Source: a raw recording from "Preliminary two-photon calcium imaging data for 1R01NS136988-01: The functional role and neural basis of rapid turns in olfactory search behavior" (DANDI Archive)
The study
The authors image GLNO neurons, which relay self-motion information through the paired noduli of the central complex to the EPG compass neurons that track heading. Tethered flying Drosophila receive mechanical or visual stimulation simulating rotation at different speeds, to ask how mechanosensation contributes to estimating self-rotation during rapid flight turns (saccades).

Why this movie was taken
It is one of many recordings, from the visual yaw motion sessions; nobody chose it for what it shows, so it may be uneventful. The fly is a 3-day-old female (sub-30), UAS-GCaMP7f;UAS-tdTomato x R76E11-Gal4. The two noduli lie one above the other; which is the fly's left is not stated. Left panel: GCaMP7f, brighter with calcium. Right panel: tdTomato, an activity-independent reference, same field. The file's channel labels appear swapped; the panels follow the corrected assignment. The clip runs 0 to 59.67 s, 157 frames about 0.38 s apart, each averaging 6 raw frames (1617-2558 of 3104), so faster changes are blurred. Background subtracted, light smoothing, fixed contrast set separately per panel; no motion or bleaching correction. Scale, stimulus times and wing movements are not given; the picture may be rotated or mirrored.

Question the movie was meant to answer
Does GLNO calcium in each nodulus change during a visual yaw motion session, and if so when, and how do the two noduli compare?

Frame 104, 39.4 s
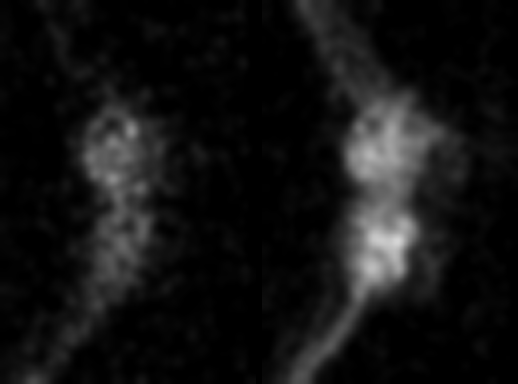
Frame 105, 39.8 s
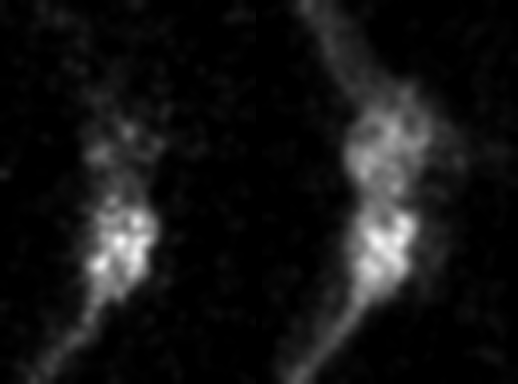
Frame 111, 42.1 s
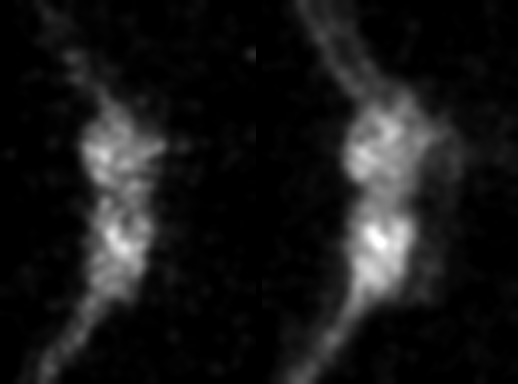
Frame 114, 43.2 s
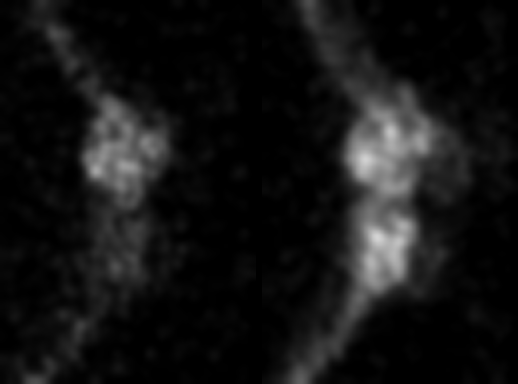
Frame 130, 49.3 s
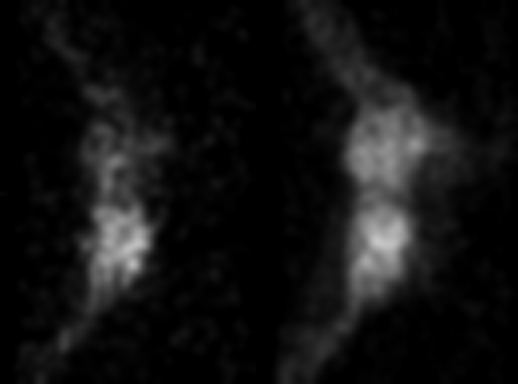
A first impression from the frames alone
Both GLNO populations strongly active together for about 2 s. Frames: at 44.0 s the lower arbor is faint and the upper bright. The lower then joins while the upper keeps its level (both clear at 45.9 s), and by 47.4 s the upper leads again. tdTomato is not brighter in either nodulus, so focus does not create the overlap. Knowledge: a pure turn-direction signal would be expected to keep the two sides opposed. Inference: a common drive such as flight state, arousal or translation may add to the direction signal, so the sum of the two sides may carry information separate from their difference. Alternation faster than the 0.38 s averaged frames is the main alternative.

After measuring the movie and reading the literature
Both nodulus inputs bright together for two seconds
In one of six recordings of tethered flies, two opposing groups of self-turning neurons that usually take turns being active were clearly both bright for about two seconds, but the averaged frames cannot tell true joint firing from very fast swapping.

The tests that would decide this could not be run: the unaveraged frames and the wing and stimulus records are not here. What can be said is narrower than the reader's inference.

GLNO neurons feed self-motion signals into the paired noduli, and in this fly the sides mostly oppose each other (r = -0.71 normalised, -0.81 raw). Against that, one episode stands out. At frame 117 the lower nodulus brightens while the upper stays high; both remain above half range for six of 157 frames, and at 123 the lower collapses. It is the only such run of four or more frames in the movie. Raw GCaMP alone finds the same six frames, at a lower threshold.

Several measurements weaken it. Raw lower brightness reaches only .35-.56 of its range; the run disappears at a threshold of 0.6; the lower flickers; its blurred axon does not clearly brighten. tdTomato falls, so focus gain, saturation and spill do not explain the overlap, but normalisation adds to it.

Seen, then, is joint brightness in averaged frames. Whether both sides fired at the same instant is untested. Each frame averages six raw frames, and this processing could have produced the overlap. A simple indicator model with sides alternating every 0.13-0.4 s closely matches the window's mean levels when rise is fast and decay is 0.15-0.3 s. The match worsens with slow rise, or with the faster decay suggested by the raw one-frame collapse. All joint frames lie in the last third, where the signal is jumpier and the image less stable. I favour fast switching, 55%, over true co-activation, 30%; the model's kinetics were assumed.

Repetition is poor. On the same count, two of five other movies have a run: the same fly's, nearer a handover and not held in raw data, and sub-25's, whose noduli are poorly separated. Three have none. No clean repeat exists. Nothing here extends to GLNO neurons in general.

The record reports no such result and no paper exists. The nearest paper opened, PMC5440168, shows P-EN nodulus activity flip-flopping with turns in walking flies and largely indifferent to forward speed, which weighs modestly against a translation signal. What remains new is one GLNO episode in flight, of untested cause.

The deciding test is to read the 15.7 Hz frames of this window beside wingstroke and stimulus. Opposed 64 ms frames would refute co-activation; jointly high frames, with steady tdTomato, would support it.

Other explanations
1. True bilateral co-activation (arousal, thrust, translation, or both turn populations on), about 30%. For: sums exceed the local one-sided chord in raw and G/R; upper hardly drops; fast decay would make mixing harder. Against: one clear episode, 0 of 5 clean repeats; no behaviour or stimulus data; lower axon gives no support; simulated alternation fits; related P-EN nodulus signals were largely indifferent to forward speed in walking flies (PMC5440168).
2. Motion or normalisation artefact, about 10%. For: tdTomato falls during the overlap; raw overlap is weaker; blur at 117; in the same fly's other movie summed activity rises as sharpness falls (rho -.42 G/R, -.17 raw). Against: only 117 of the six is below .97, equally or more blurred 123, 125 and 126 are not joint, and raw lower still doubles.
3. Slow handover with indicator persistence, about 5%. Against: the upper is high before and after; the lower ends in one frame.

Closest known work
Nearest: PMC5440168 (Turner-Evans 2017; passages opened). P-EN calcium in the paired noduli flip-flops as walking flies turn; the difference tracks angular velocity (R 0.65), responses largely indifferent to forward speed. Same: paired noduli, opposition. Left as new: GLNO rather than P-EN, flight, and one joint-bright episode of untested cause; the passages read mention none.
PMC9477501 (Hulse 2021; opened): connectome; 4 GLNO cells, input to PEN in the noduli. Anatomy only.
PMC10175609 (locust; opened): nodulus columnar CL2 cells are turn-direction tuned; other cells respond to any optic flow; GLNO/TN proposed as asymmetric input. Different species and method.
PMC10354172 (bee; opened): cites TN neurons as weakly or not responsive to yaw. Different species.
PMC7793622 (opened): LNa airflow tuning, another nodulus input.
Ten searches of titles and abstracts showed no GLNO calcium paper; that is weak evidence of absence.

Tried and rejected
- Focus as sole cause: tdTomato falls, not rises.
- Spill from the upper nodulus: cores, row profiles and two-state unmixing (sums 1.02-1.42) keep the lower signal.
- Saturation, repeated frames: none in the window.
- 'Sum above one excludes alternation': rejected by simulation.
- rec_16171163 as a clean repeat: noduli poorly separated.
- rec_16171171 as a clean repeat: run not held in raw.
- First registration script failed; rewritten.

